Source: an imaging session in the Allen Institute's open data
# Neurons that fire when the mouse runs and the screen is empty

In this patch of mouse primary visual cortex, some of the busiest neurons were busiest when there was nothing to see. Three cells fired most when the mouse ran in front of a grey screen, and drifting stripes cut their firing to about a third. One of them repeatedly jumped to a depolarised plateau and stayed there for up to half a second. Four other cells did the opposite: they were nearly silent on grey and fired to stripes of one orientation. While the mouse ran, activity passed back and forth between the two groups as the stripes came and went.

The recording followed membrane voltage, so it also gives a view beneath the spikes. Most cells appeared slightly depolarised by the stripes, although few fired to them. All of this comes from 29 cells in one mouse over three and a half minutes. It shows that these behaviours exist side by side, but says little about how common they are.

## The cells and the experiment

Excitatory neurons in layer 2/3 of visual cortex combine visual input, much of it from layer 4, with feedback from other areas and with signals about movement and arousal. Local inhibitory neurons help decide which of these inputs lead to spikes. It is well established that running increases the visual responses of these cells (Niell and Stryker, 2010; Polack and colleagues, 2013).

The mouse was a four-month-old male, head-fixed on a running disc, with no task. Viruses targeted excitatory neurons with VADER1, a red protein that brightens when the membrane depolarises. A fast two-photon microscope followed 14 cell bodies at a depth of 112 micrometres and 15 at 139 micrometres, near the top of layer 2/3. Voltage is given here as percent change in brightness, since no calibration in millivolts exists for these cells. The sensor's developers report that it favours spikes and responds only weakly to smaller voltage changes (2026 preprint).

After 29 seconds of an empty screen, presumably grey, the mouse saw full-screen gratings drifting in eight directions at two cycles per second. Each lasted two seconds, usually followed by one second of grey. The recording covers 51 gratings and seven blank trials. The mouse ran for the first 141 seconds and then sat still, apart from two short bouts. Stillness therefore came late, when the sensor was fading towards half its starting brightness.

Eleven cells fired clear spikes, flashes of 18 to 29% lasting a few milliseconds, at session averages of 0.2 to 1.2 per second. Small spikes were missed, so these rates are underestimates. The other 18 cells, called quiet here, had too few spikes to tell from noise. Seven of the spiking cells, grouped after their responses had been seen, are named A to G below.

## Three cells prefer running without a grating

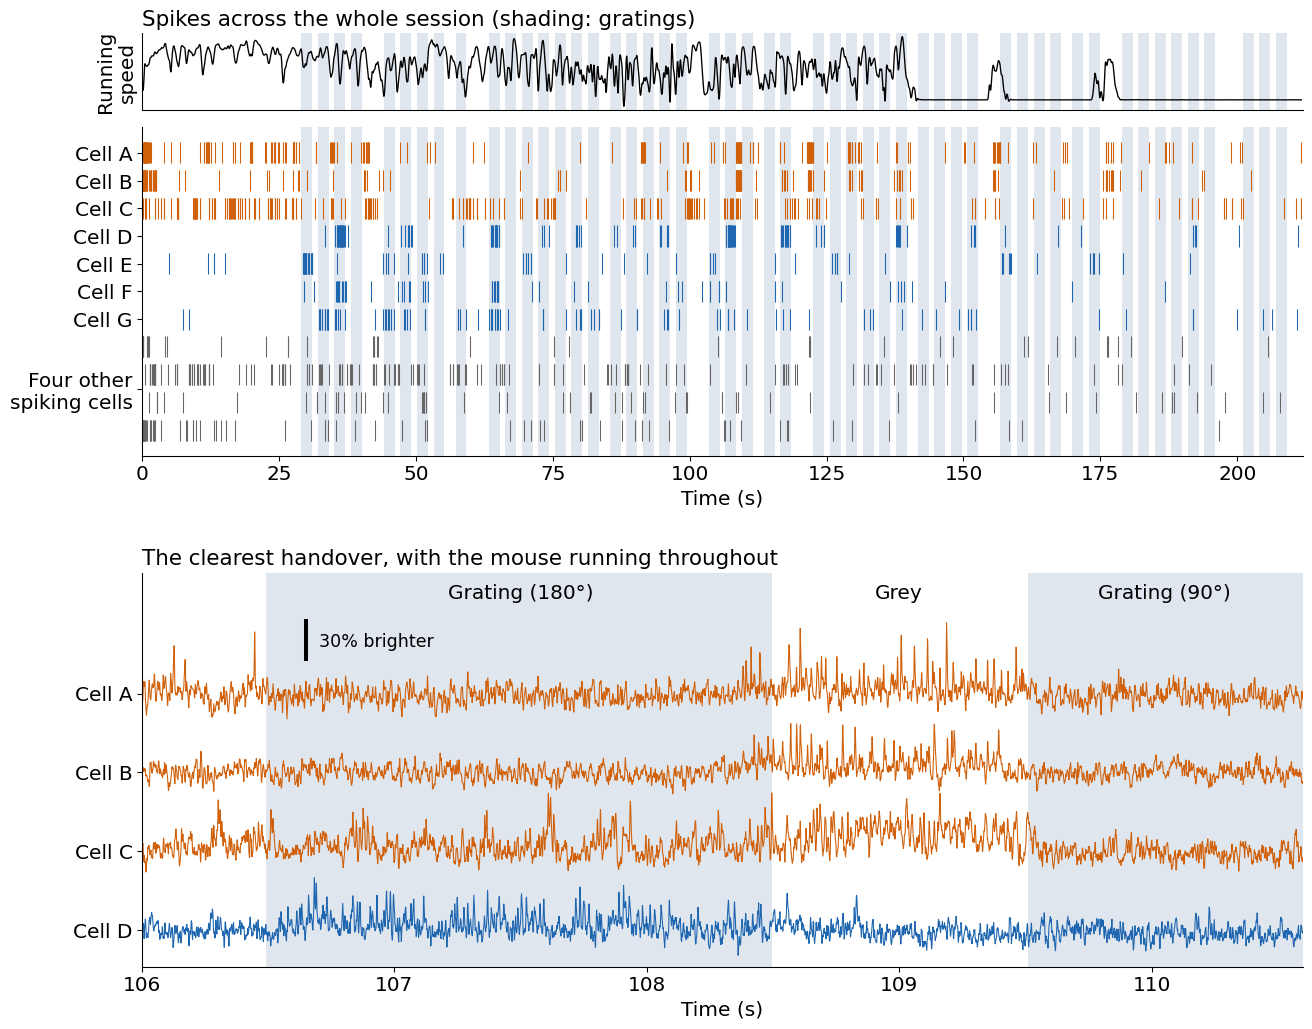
Cells A, B and C (orange) were active before the first grating appeared, while cells D to G (blue) waited for it. The lower traces show the clearest handover. Cell D fires through its preferred grating, the orange cells take over for the grey second, and they fall silent when the next grating arrives.

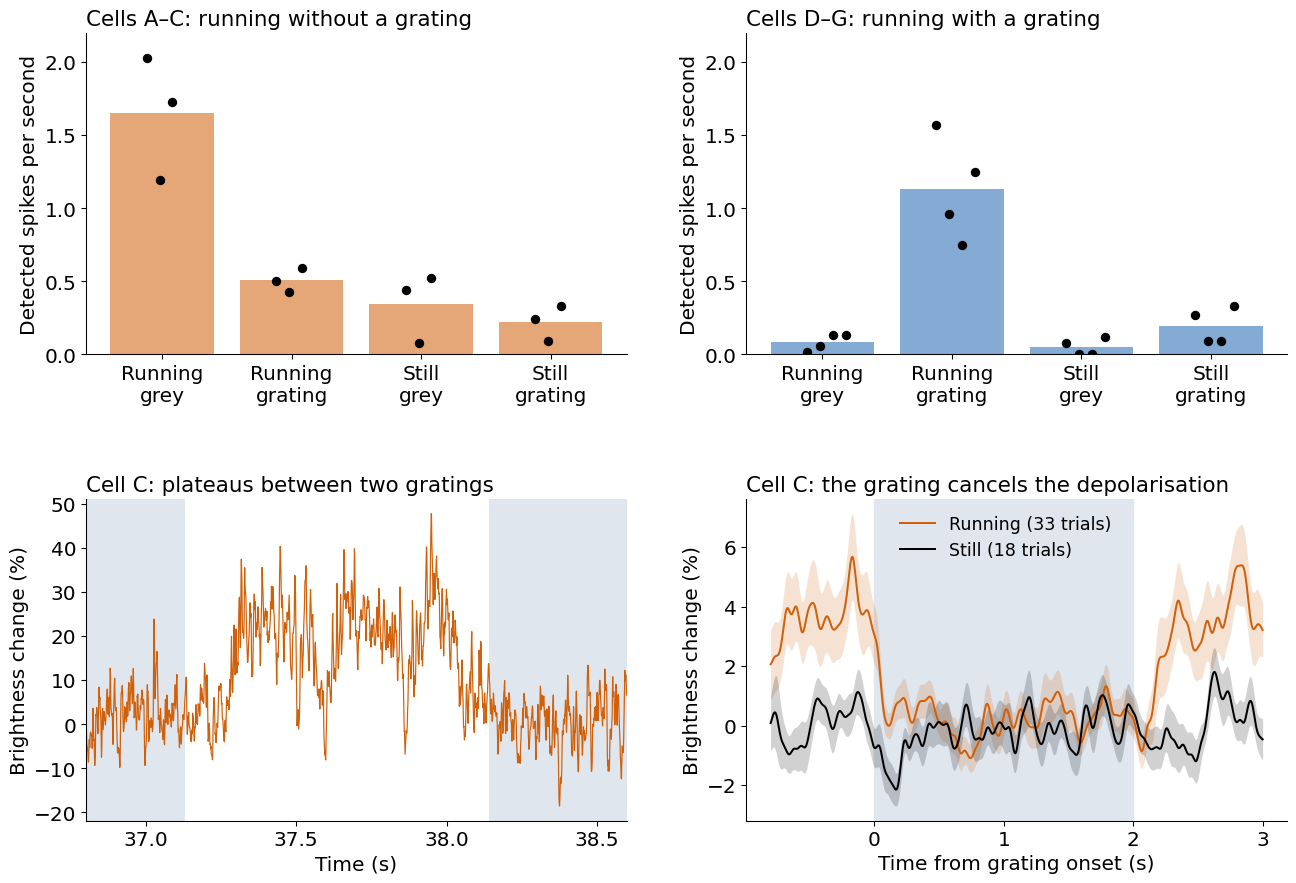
Cells A to C averaged 1.65 spikes per second when the mouse ran in front of grey. They dropped to 0.51 when it ran in front of a grating, 0.35 when it sat in front of grey and 0.22 when it sat in front of a grating. Cells D to G showed the complementary pattern during running, with 0.09 spikes per second on grey and 1.13 during gratings.

Suppression by gratings was clear in A and C (each p < 0.01 against time-shifted spike trains). It was less certain in B, which belongs in the group mainly because it fired together with A.

A fading sensor cannot explain the link to running. When the mouse briefly ran again late in the session, the three cells returned to 2.6 spikes per second during the five seconds in which the screen was grey. Movement of the brain is also an unlikely source, since quiet cells showed no extra spike-like events when the mouse ran in front of grey. Once the mouse was running, going faster did not increase the three cells' activity. They seem to follow the active state, which could mean arousal as much as locomotion.

Other work offers two readings. Some layer 2/3 neurons are excited by locomotion and hyperpolarised by visual motion, so they could signal that the animal is moving while the scene is not (Jordan and Keller, 2020). Alternatively, running is known to boost responses to weak contrast in layer 2/3 pyramidal cells and in the VIP interneurons that disinhibit them, whereas strong contrast recruits somatostatin interneurons (Millman and colleagues, 2020). Both readings involve state-dependent excitation opposed by visually driven inhibition. The screen here never moved in step with the mouse, so this session cannot show that the cells compute a prediction error.

## One cell holds plateaus, and gratings remove them

Cell C did more than raise its rate. On 45 occasions it stayed at least 10% brighter than baseline for longer than a tenth of a second. These plateaus lasted a median of 0.17 seconds, and the longest lasted 0.58. Their typical height was 16%, about 70% of the height of the cell's own spikes. Once movement of the image was allowed for, no other cell had more than a few such events.

All 45 plateaus occurred during running. They filled about a tenth of the time spent running in front of grey, under 1% of the time spent running in front of gratings, and none of the time spent still. During the long run, 29 of the 33 plateaus that followed the first grating fell on grey, although grey took up only 43% of that period (p < 0.001).

The average response makes the interaction plain. In the running mouse, the cell sat 3.8% above baseline before a grating and fell to 0.3% during it, with most of the fall in the first tenth of a second. In the still mouse it started near baseline, and the grating had little lasting effect. The grating thus removed a depolarisation that appeared only with running. Suppression was not uniform, however. The cell fired as much during gratings drifting at 180° as during blanks, 1.9 spikes per second, and almost never during the two perpendicular directions.

Abrupt, sustained depolarisations like these suggest a regenerative current, such as a dendritic calcium or NMDA-receptor plateau, which inhibition could prevent. That is a guess. Very fast bursts could blur into a similar shape, and an unhealthy cell might repolarise poorly. Even in that case, the timing of the plateaus followed behaviour and the screen.

## Two cells fire in shared episodes

Cells A and B did not fire steadily during running. They shared six episodes lasting 0.7 to 1.5 seconds, in which each fired 4 to 15 spikes per second. All six came during running, wholly or mostly on grey. Cell C was depolarised by 7 to 14% during the last four. The first was a special case: it coincided with the start of scanning, which may have startled the mouse, and four other cells also fired unusually fast.

During running on grey, leaving out those opening seconds, the spike counts of A and B in quarter-second windows correlated at 0.57. The next best of the 55 pairs of spiking cells reached about 0.3, and the median pair was at zero. A and B were not one neuron seen twice. Only eight of their spikes coincided within two milliseconds, against about five expected from their shared changes in rate.

The episodes were not simple rebounds from the end of a grating. The one illustrated began just before the grating ended, several arose well into a grey period, and a briefer one occurred in the middle of a grating. The likeliest explanation is an intermittent input that reaches these cells and spares most of their neighbours. It could be tied to arousal or eye movements, neither of which could be measured here.

## Many cells brighten, but few fire selectively

Gratings brightened 25 of the 29 cells, including 17 of the 18 quiet ones, relative to the grey before and after. In quiet cells the shift averaged 1.0%, against zero on blank trials. The exact count is soft: measured against the preceding grey alone, and without correction for movement of the image, it was 19 cells. Stray light from the screen is an unlikely cause, since a grating shown after the laser had gone off left almost no trace. The brightening probably reflects depolarisation, but a signal this small and widespread could come partly from neighbouring labelled membranes.

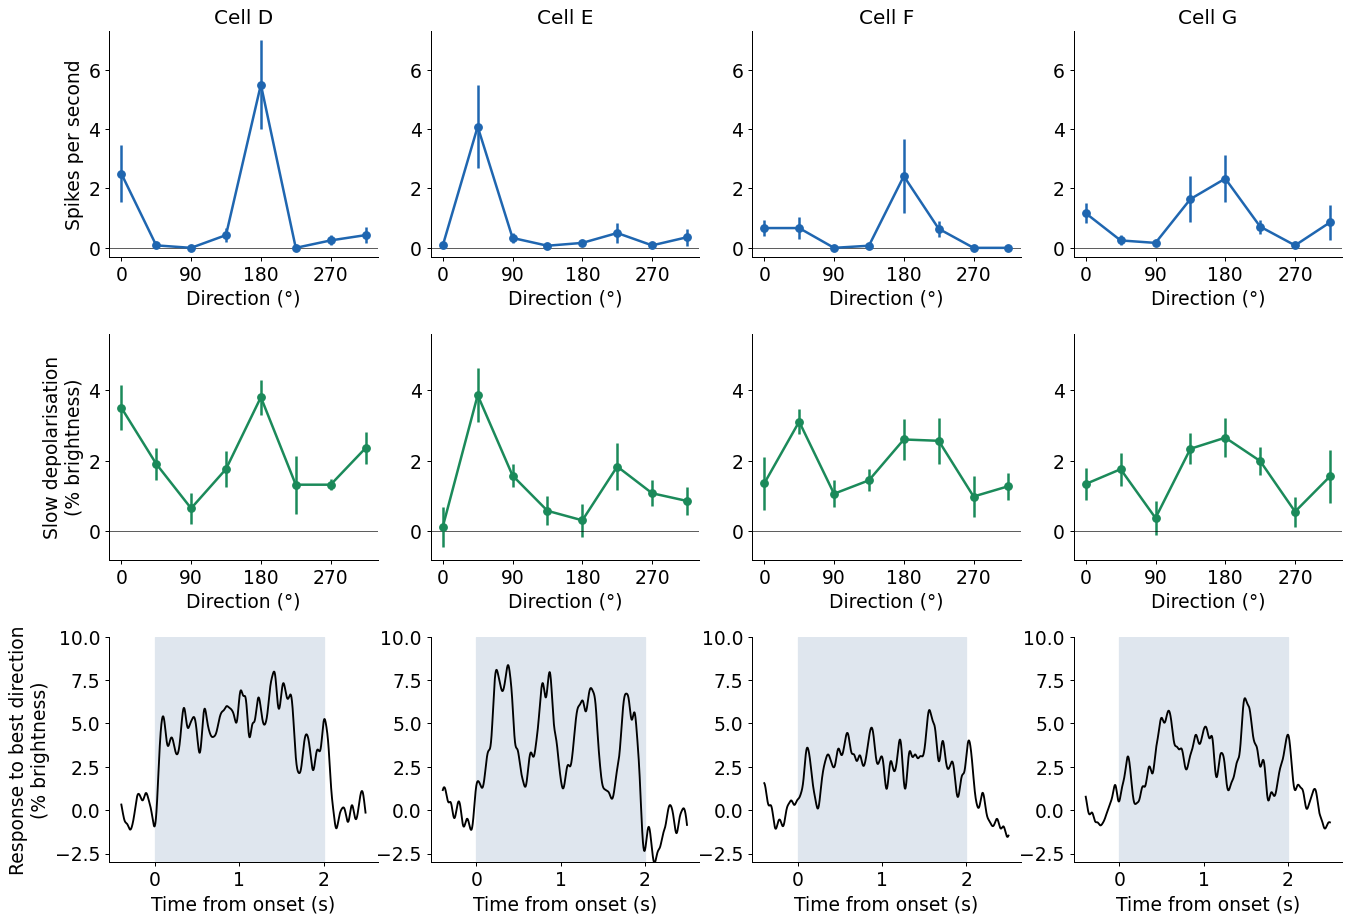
Only cells D to G showed a clear overall increase in firing. At their best directions, 180° for three of the four, they fired 2.3 to 5.5 spikes per second. Gratings at right angles to the best one evoked at most 5% as many spikes, yet still produced 17 to 39% as much slow depolarisation, measured with the spikes removed.

This resembles the familiar sharpening by spike threshold, in which input is broadly tuned and only its peak produces output. However, the response to perpendicular gratings, about 1% or less, was close to the signal shared by the quiet cells, so background could account for much of the breadth. Cell F also fits imperfectly: it depolarised at least as much at 45° as at 180°, yet fired mainly at 180°.

The four cells differed in timing. Cells E and G followed the individual stripes, as classical simple cells do, and E shows four distinct waves in two seconds. Their firing was modulated at the stripe frequency by 1.2 and 1.05 times its mean. Cells D and F responded steadily, like complex cells, with ratios below 0.5. Cell D depolarised within about 30 to 40 milliseconds of the measured screen change.

Their orientation preferences held. Between the first and second halves of the trials, preferred orientation moved by only 1 to 14 degrees and tuning curves correlated at 0.82 to 0.97, although D lost its early bias for one of the two opposite directions. Two more weakly tuned cells were less consistent.

## The first fifth of a second changes sign over the session

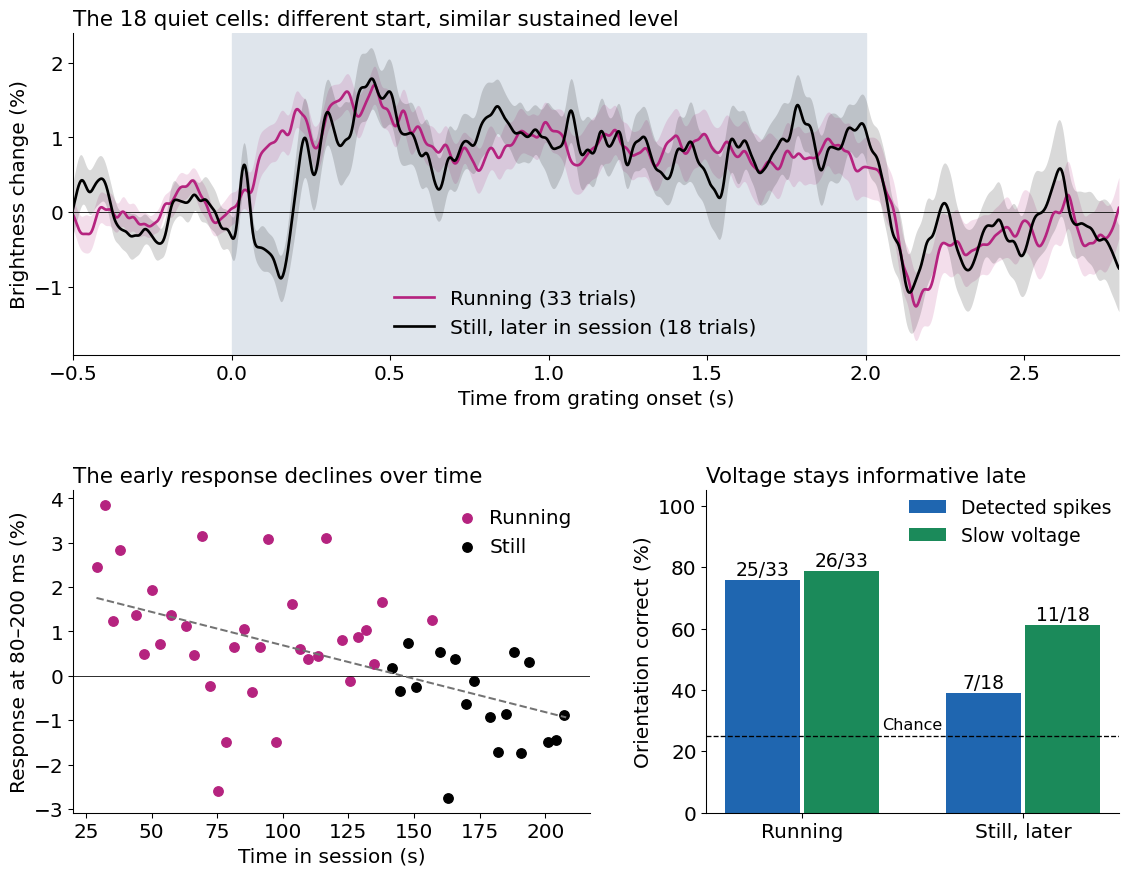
The quiet cells reached the same sustained level whether the mouse ran or sat, 0.8 and 0.9% respectively, but they got there differently. During running they rose without a dip. During stillness they gave a brief upward blip, fell below baseline with a trough near 160 milliseconds, and only then rose.

Between 80 and 200 milliseconds after onset, the average response was +0.9% in running trials and −0.6% in still trials (p < 0.001, for a window chosen after seeing the response). The difference appeared at both depths. Without movement correction the running response was only +0.4%, but the difference remained (p = 0.01). In both states, the end of the grating brought a brief undershoot of about 1%.

A plausible mechanism is that, in the resting cortex, the first volley of excitation triggers a wave of inhibition or a pause in recurrent activity, and that arousal weakens this wave. Whole-cell recordings have shown that locomotion alters the subthreshold response to visual stimuli (Bennett and colleagues, 2013). But the still trials here were also the late trials, and the early response declined throughout. It averaged +1.9% for the first eight gratings, +0.7% for the rest of the long run, and about −0.2% and −0.9% for the first and second halves of the still trials. Running had no significant effect once a steady drift was allowed for (p = 0.35). Repeated exposure or slowly waning arousal therefore explains the change as well as stopping does.

## A handful of cells carries orientation, even as spikes fade

The average voltage of a few cells, relative to the shared signal of the quiet cells, was enough to identify which of four orientations had been shown on a held-out trial. Chance was 25%. One randomly chosen spiking cell gave 32%, five gave 57% and all eleven gave 73%. The best five, chosen without the test trial, gave 75%. The 18 quiet cells together reached 39%, or about 50% with a readout that allowed for their shared noise. They thus carried weak orientation signals of their own, but added little to the spiking cells. All 29 cells identified the exact direction, one of eight, on about half of the trials.

Slow voltage held up better than spikes late in the session. Detected spikes gave the right orientation on 25 of 33 running trials but only 7 of 18 still trials, which is not reliably above chance. Slow voltage with the spikes removed succeeded on 26 of 33 and 11 of 18, the latter still well above chance (p = 0.001). At their preferred orientations, cells D to G lost on average about 70% of their detected spikes but only about a quarter of their depolarisation.

It is tempting to conclude that tuned input persists at rest and that running lifts it over threshold. That would fit earlier work, but this session does not establish it. The four cells' firing to gratings had already fallen from 1.8 to 0.7 spikes per second over the first four rounds of stimuli, while the mouse was still running. Spikes also shrank optically, by about a quarter in the clearest cell. A shrinkage of one fifth would by itself cut detection two- to threefold, against an observed sixfold drop. The safe conclusion is that these cells remained tuned to the end.

## Slow fluctuations are shared across both depths

From one repeat of a grating to the next, the cells' slow responses rose and fell together. A single shared fluctuation accounted for about half of this variability. Pairs at the same depth correlated at 0.49 and pairs at different depths at 0.48, so 27 micrometres of depth made no difference. The shared signal may be common synaptic drive, though background fluorescence and changes in blood volume could contribute. Spike counts on the same trials correlated at only about 0.1 in the typical pair, although such sparse counts understate shared input.

Cell roles may have differed with depth. Cells A to C all lay in the upper plane, and all three spiking cells in the lower plane were tuned to gratings. With eleven spiking cells, that could be coincidence. Sideways distances between cells were not available.

## What the circuit appears to do

In this mouse, a grating appeared to give most recorded cells a small push and drove a few to fire selectively. It also suppressed a separate few that were active when the animal ran past nothing. The top of layer 2/3 was therefore active in both situations, and what changed was which neurons fired. The working guess is that an input tied to the active state favours a small, partly coordinated group of cells, and that inhibition recruited by strong visual patterns holds this group down. Coupling the screen to the wheel, and varying contrast, would show whether these cells signal missing visual motion or simply prefer a weak stimulus.

